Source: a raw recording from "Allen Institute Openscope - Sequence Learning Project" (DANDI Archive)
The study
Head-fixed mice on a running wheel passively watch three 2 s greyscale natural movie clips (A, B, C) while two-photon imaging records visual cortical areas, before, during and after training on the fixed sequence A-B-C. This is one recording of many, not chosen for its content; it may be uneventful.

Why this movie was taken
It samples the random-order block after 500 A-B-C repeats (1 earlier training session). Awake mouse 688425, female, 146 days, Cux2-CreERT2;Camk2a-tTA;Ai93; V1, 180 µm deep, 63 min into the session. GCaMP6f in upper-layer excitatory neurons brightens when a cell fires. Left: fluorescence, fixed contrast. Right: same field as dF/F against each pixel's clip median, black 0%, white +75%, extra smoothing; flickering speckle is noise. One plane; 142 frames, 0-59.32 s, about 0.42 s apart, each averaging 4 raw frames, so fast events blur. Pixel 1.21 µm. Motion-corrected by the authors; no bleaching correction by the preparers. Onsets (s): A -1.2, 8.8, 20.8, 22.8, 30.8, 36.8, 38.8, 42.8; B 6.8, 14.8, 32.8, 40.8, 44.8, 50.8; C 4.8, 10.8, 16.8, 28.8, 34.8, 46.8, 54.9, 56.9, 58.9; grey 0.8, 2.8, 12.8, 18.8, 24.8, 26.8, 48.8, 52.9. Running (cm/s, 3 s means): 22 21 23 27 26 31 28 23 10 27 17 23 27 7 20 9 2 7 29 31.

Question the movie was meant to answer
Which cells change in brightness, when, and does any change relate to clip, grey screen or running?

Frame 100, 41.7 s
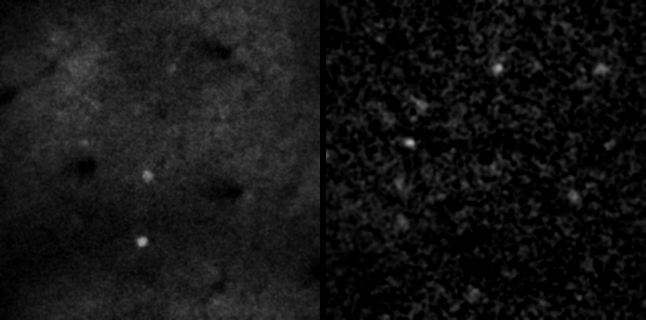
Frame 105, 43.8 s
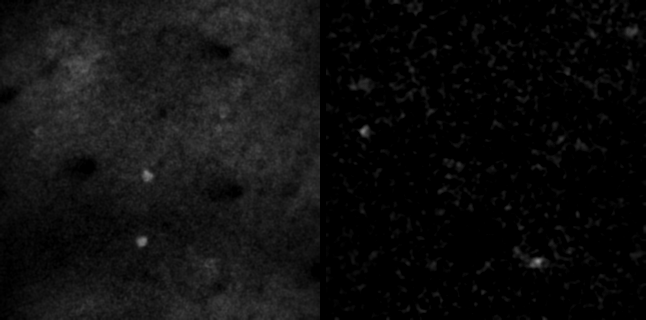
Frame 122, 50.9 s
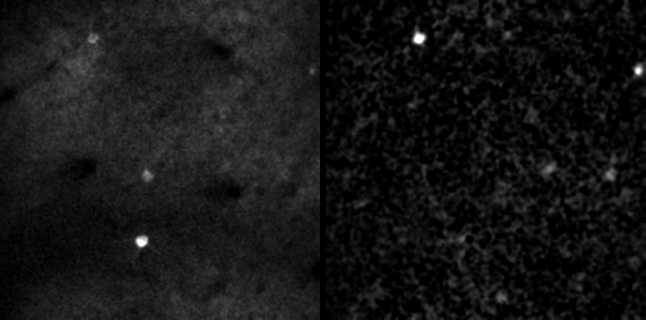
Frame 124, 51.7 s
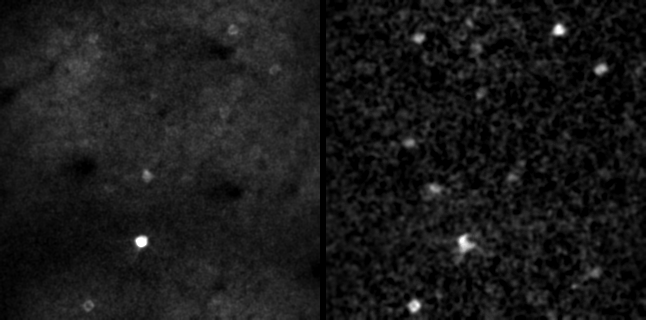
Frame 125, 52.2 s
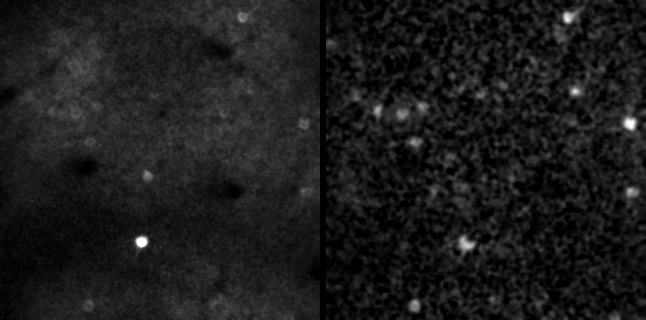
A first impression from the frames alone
Clip B may recruit an alternative cell set when the usual B pair fails or splits. The usual pair misses the B that starts at 40.8 s, and the upper partner also misses the B at 50.8 s. In just these two Bs the same other positions appear: a cell above the vessel-side neuron at 41.7 and 51.7 s (both 0.9 s into B), then an upper-left cell and the side cell at 42.1 and 52.2 s (1.3-1.4 s in; the side cell is weak at first and strong later). The first cell is not visible at the matching phase in the Bs at 15.6 and 33.7 s, when the pair fires. Inference: variability may be a switch between two B representations rather than random loss. A changed gaze would move the image across receptive fields and could do this; a change of state is another option. Mean running was low in both, but it was also low in the B at 44.8 s, when the pair fired. The 1.3 s phase of the other Bs is not among the displayed sheets, so exclusivity is shown only for the 0.9 s cell.

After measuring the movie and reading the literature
When usual neurons skip a clip, others answer
In two of six showings of one film clip, a usual pair of neurons stayed partly or wholly silent and three others fired, but three days later one of those three answered all eight showings, so this is better read as ordinary variation from showing to showing than as a switch between two codes for the clip.

Two tests the switch idea needs came out against it, and one could not be run. The alternative cells are not significantly anticorrelated with the usual pair in new trials, the deviant trials do not form a cluster, and eye position and pupil were unavailable, so the cause is untested.

What is seen is real. In the main movie the lower-corner neuron responds in 5 of 6 Bs and the upper one in 4 of 6. Both miss the B at 40.8 s; the upper alone also misses 50.8 s. In those two Bs three other neurons respond at 6.7-19.6 sd, in the order described. One of the three, just above the vessel-side neuron, is flat in the other four Bs. The upper-left and side cells give weak responses in some of them, so strict exclusivity holds for one of three cells. Motion, neighbour leakage, focus and frame averaging do not explain the events.

The coincidence is modest. Four cells are active in exactly those two Bs against 1.27 expected (p=0.015), but p=0.099 when any pair of Bs could have been chosen. The two deviant trials correlate at 0.25, while the one at 50.8 s correlates 0.35-0.36 with two ordinary Bs.

The same field was recorded again three days later. The upper-left cell responds in 8 of 8 Bs, including three in which both pair cells fire. The side cell fits the idea in one B, but also fires at that B's onset. The third cell is silent in all eight and may be out of plane. This is weaker than a full test: no B there has both pair cells failing, and the deviant trials do not match across days.

Variation is partly shared in the main movie (p=0.016) but not in the follow-up (p=0.275), where strong negative pairs do exceed chance (p=0.011). Running is not a sufficient explanation: the pair fires at 10 and 11 cm/s, the latter the same speed as the follow-up's deviant B. Gaze remains a possibility only.

Across three V1 movies from two mice, a split by running speed separates trials in 2 of 8 testable clip-movie combinations (both clip C, p=0.029 each, uncorrected). I do not extend this to clip B. Dependence of movie responses on behavioural state, and receptive-field displacement by pupil movement, are already published (PMC9481246), as is variable gain of timed episodes over weeks (PMC8397750). What is left as new is a small example with six trials.

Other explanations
1. Discrete switch between two B representations, about 10%. For: 4 exclusive cells (p=0.015 uncorrected), rho -0.77 with the upper cell in 6 chosen trials, strong negative pairs above chance in the follow-up (6.7 vs 2.6%, p=0.011). Against: tests 1-4.
2. Fully independent variability, about 20%. For: corrected subset p=0.099, negative pairs at chance in the main movie (p=0.13), follow-up PC1 p=0.275. Against: main PC1 p=0.016; follow-up negative pairs p=0.011.
3. Gaze displacement (one candidate within the best explanation). Weak hint: the B cell at (277,69) reaches 27% at 0.4 s in B 40.8 and 66% at 0.5 s in 50.8, versus 4% at 0.4 s in 32.8. But it also reads 24% at 0.6 s in 44.8, when the pair fired, and 0.42 s averaging limits timing. No eye data.
4. Focus shift: disfavoured. Structure correlation 0.766-0.783 across Bs, frame sd 0.009; it is slightly lower (0.766-0.770) in all three late Bs, including 44.8 when the pair fired. In the other V1 mouse still-versus-run images 0.985, still halves 0.982.
5. Leakage from the C cell at (80,152): excluded in the main movie, flat at those times.
6. Preceding clip: 40.8 follows A, 50.8 follows grey, and pair-firing Bs follow C, grey, A and A; this does not separate them.
7. Processing: projection is excluded because this is one plane, and the clip is continuous. Averaging 4 raw frames (0.42 s) could halve a brief peak or shift timing but not erase the lower-corner response, which normally lasts at least 3 frames. The per-pixel median baseline cannot swap cells. The 60 s excerpt, with 6 Bs, is the main risk: coincidence looks like structure.

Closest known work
Nearest: PMC9481246 (opened, passages). Similarity of mouse V1 population responses to repeats of a natural movie falls as pupil size or running differ; pupil-centre shifts are proposed to move receptive fields and change which units are active. Same: repeated movie, state- or gaze-dependent similarity. Differs: 30 s movie, spikes, many repeats; it does not describe cells swapping between single 2 s trials in the passages read.
PMC8397750 (opened, passages): V1 movie responses are timed episodes, stable in time and variable in gain across weeks. Same: the upper-left cell keeps its phase and changes strength over three days. Differs: across weeks.
PMC8967903 (opened, passages): V1 has cells tuned positively and negatively to running. Differs: decoding of gratings, no clip-specific cell sets.
PMC11888233 (opened, passages): L2/3 V1 cells differ by module in locomotion modulation. Differs: gratings, mostly positive gain.
PMC8397766 (not opened, abstract only): movie responses drift across sessions.
Left as new: only the particular cells and trials in this field.

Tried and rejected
Two-cluster structure for B: not found. Cross-day match of 136 ROIs: no reproducible alternative vector; the control works (main C vs follow-up B -0.02, B vs B 0.37). Running as explanation of B similarity: Mantel rho 0.00 main and -0.23 follow-up (p=0.13), fast/slow p=0.40 and 0.071. Main clip C Mantel (rho -0.66, p=0.002) rests on one slow trial and gives p=0.125 by exact label permutation. Mouse 688426 Mantel p: C 0.0014, A 0.068, B 0.12; exact label tests 0.029, 0.086, 0.333. State-exclusive cells there, with groups set by speed in a check: C 16 vs 4.9 permuted (p=0.029), A 9 vs 3.7 (p=0.086), B 5 vs 2.0 (p=0.333). Same-mouse follow-up C 12 vs 4.4 (p=0.029), but follow-up B 3 vs 5.1 (p=0.96), main B 6 vs 4.6 (p=0.30). AM movie: little running, not usable. The cell above the vessel neuron was silent in 8 of 8 follow-up Bs, but I could not identify it independently there (no local event of its own), so it may be off-plane and counts only weakly.

